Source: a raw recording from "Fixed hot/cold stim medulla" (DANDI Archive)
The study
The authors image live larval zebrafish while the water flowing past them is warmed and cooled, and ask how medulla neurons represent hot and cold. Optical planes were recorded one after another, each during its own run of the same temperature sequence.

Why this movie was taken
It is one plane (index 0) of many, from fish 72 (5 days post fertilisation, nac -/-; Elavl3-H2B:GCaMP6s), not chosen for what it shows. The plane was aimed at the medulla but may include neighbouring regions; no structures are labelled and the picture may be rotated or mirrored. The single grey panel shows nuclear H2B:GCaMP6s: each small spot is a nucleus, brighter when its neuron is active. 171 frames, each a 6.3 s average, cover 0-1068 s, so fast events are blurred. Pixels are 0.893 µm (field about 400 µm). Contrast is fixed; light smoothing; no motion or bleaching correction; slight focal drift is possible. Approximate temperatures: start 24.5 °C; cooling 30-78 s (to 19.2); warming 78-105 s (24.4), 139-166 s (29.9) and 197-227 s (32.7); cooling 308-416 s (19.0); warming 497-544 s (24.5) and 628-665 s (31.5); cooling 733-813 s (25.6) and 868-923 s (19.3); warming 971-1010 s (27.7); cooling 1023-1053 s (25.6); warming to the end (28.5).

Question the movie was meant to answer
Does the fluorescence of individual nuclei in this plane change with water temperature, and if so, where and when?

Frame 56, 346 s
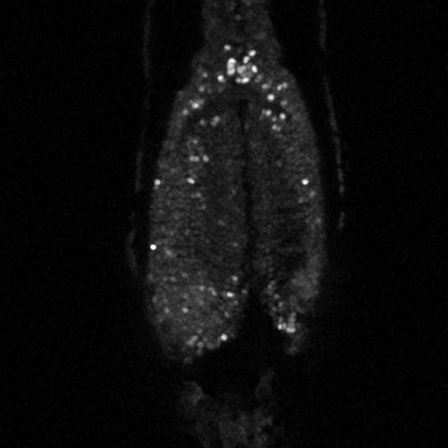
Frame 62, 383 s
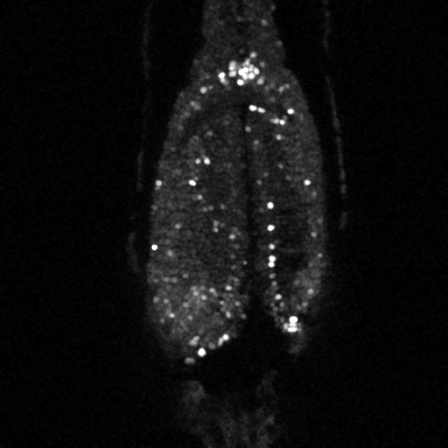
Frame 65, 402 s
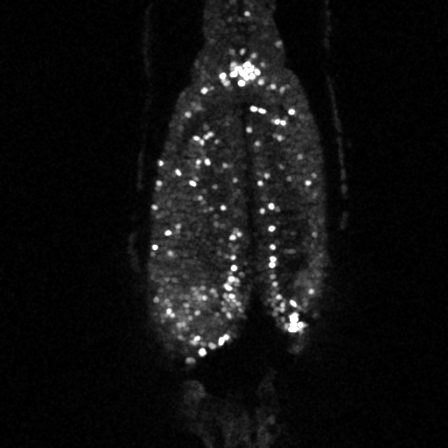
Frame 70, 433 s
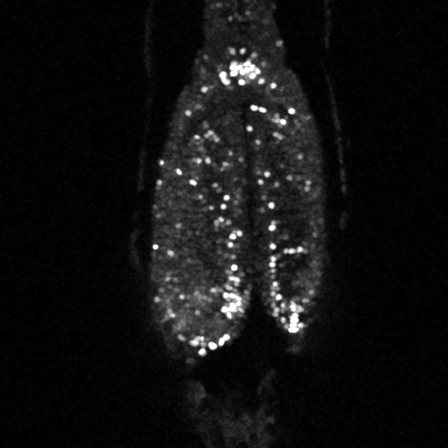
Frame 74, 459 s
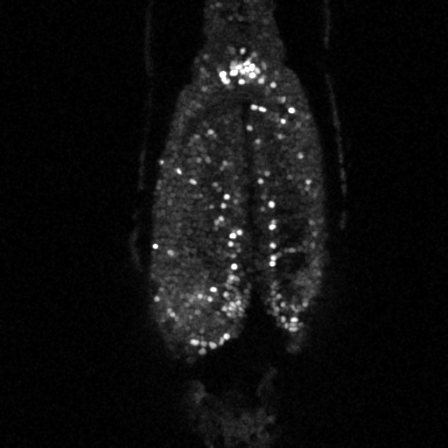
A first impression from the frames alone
The neck cluster looks like a mosaic of hot- and cold-preferring neurons, not one group active at both extremes. In heat (302-346 s, again 729-760 s) an off-midline pair on one side and a single nucleus on the other are the brightest members, while the central nuclei are dim. By 383 s in the cooling the balance inverts: central and neck-base nuclei become saturated while the heat-bright pair turns grey. The cold pattern returns at 905-942 s. The summary treats the cluster as one group signalling either extreme; these frames suggest opponent neighbours, perhaps with some shared cells. Pooling over the cluster would create an artificial U-shaped response.

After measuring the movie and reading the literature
Neck cluster is mainly cold-driven, not opponent
In one plane of one larval zebrafish, 17 of 26 cells in a small midline group at the narrow end of the hindbrain brighten in cold water even when similar focal positions are compared, while at most three or four brighten mainly in heat and neighbouring cells do not work as opposites.

The narrow end of this hindbrain plane carries a compact midline cluster beside a dark opening, probably caudal (inference from shape; nothing is labelled). The first reader saw its bright members change between heat and cold and proposed opponent neighbours.

Three tests the claim needs could not be run: a z-corrected recording, unsaturated raw data and a second fish. The named 'heat-bright pair' also fails its check. Neither nucleus dims clearly from frame 49 to 65 (0.71 to 0.72; 0.59 to 0.55); they look grey because their neighbours overtake them.

The change itself is real. Central nuclei rise from about 0.2 to near saturation during cooling, and the pattern returns in the later cold. The main danger is focus. The fine texture of inactive nuclei, which should stay constant, follows temperature with r=0.93, and with r=0.92 when templates come only from earlier frames. In fish 88 a similar shift is plain to the eye. I therefore compared frames with similar texture. In the strictest late set, 17 of 26 nuclei are more than 30% brighter in cold than at neutral. Matching is imperfect, three nuclei labelled cold or dual fail it, and a collinear regression assigns two nuclei mainly to texture.

Heat is weaker. Four of 26 nuclei are labelled hot, and three of these exceed late neutral in loosely matched heat frames; nucleus 26 is the clearest, up 156% in heat and unchanged in cold. With early neutral frames its advantage shrinks to 0.31 against 0.21. Six or seven nuclei looked active at both extremes, but only three of seven pass the same loose heat test, so I do not claim dual coding or a true U-shaped pooled response.

Opponency is not seen. Of 64 close pairs none is below -0.3, with or without removing the texture signal, and none of 46 pairs 7-12 px apart. The adjacent band gives 20% of pairs below that value, so the measurement can find opposites. Light spill and shared bursts could still hide weak opposition.

The 6.3 s averaging hides fast events, display clipping hides peak cold size, and single-plane imaging creates the focus confound; averaging alone cannot produce the repeated cold rise. Neck cells in fish 88 look mixed at face value, but refocusing could do that. No other movie tests the cluster.

Cold-excited hindbrain neurons are already reported in larval zebrafish (PMC10310322). The best reading is a local, mainly cold-driven group in one plane of one fish, with a few possible heat cells. Its cause and identity are untested.

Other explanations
A. Opponent hot/cold mosaic (first reader), about 10%. For: 4 of 26 nuclei are labelled hot, and 3 of these 4 exceed late neutral in hot frames of loosely matched texture (nucleus 26 by 156%, 15 by 60%, 30 by 42%). Nucleus 26 is the best case of a real heat cell; it is unchanged from neutral in matched cold (-6%). Against: 0 of 64 close pairs are clearly opposed; 0 of 2 cells of the named pair switch; the hot-neutral texture indices still differ (0.25 v 0.01); with early neutral frames included nucleus 26 is only 0.31 v 0.21 and flank nuclei 0 and 16 are unchanged.

B. Whole switch is axial drift, about 5%. For: texture tracks temperature at 0.92-0.93; two nuclei regress mostly on texture. Against: 17 of 26 keep a cold increase in matched frames.

C. Many cells active at both extremes (U-shaped), about 7%. For: 6-7 of 26 pass without focus control; 3 of 7 (45, 50, 51) exceed late neutral in loosely matched heat; the uncontrolled pooled trace is 0.55 / 0.24 / 0.29 in cold / 24-28 C / heat. Against: 4 of 7 fail that heat test. At fixed texture the heat arm is inconsistent: warm 0.279 against 0.374 for all neutral frames but 0.176 for the few late ones. I therefore do not claim that the U is real, nor that pooling opponent cells creates it.

D. Indicator brightness changing with temperature, about 3%: dim background spans only about 4.8-6.8 in 100 units, against several-fold nuclear changes.

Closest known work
Nearest: PMC10310322 (opened by passages). Two-photon nuclear GCaMP6s in larval zebrafish with random laser heat; several thermosensory classes, including neurons excited by colder temperatures, mostly in hind- and midbrain, and a heating-rate class almost exclusively in hindbrain. Same: cold- and heat-related hindbrain neurons. Different: laser heating rather than flow cooling to 19 C; the passages read do not describe a midline neck cluster. Left as new: only the location and compactness of this cold-driven group, in one plane of one fish.
PMC12151342 (opened by keyword, a check, only a reference-list hit; abstract): thermosensory-motor mixing in zebrafish; nothing on this cluster.
PMC4123881 (opened by passages): mouse dorsal horn, pinch-, brush- and heat-responsive cells share layers; no cold found in the passages.
PMC7318612 (abstract only): z-motion artefacts in single-plane imaging; relevant to the confound.

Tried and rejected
Opponent neighbours: 0 of 64 pairs below -0.3, with and without texture regression. Bimodal preference: histogram shows one main cold-side peak with a small hot tail, no formal test. Drift as sole cause: rejected for most cold nuclei, not excluded for hot ones. Dual-extreme cells: claimed in my first draft, withdrawn after matched tests. Regression on texture and temperature arms: collinear, reported but not relied on. Fish 88: 16 cold, 15 hot, 5 both, 19 neither and 23% of close pairs below -0.3. This would favour a mosaic at face value, but its refocusing could produce it.

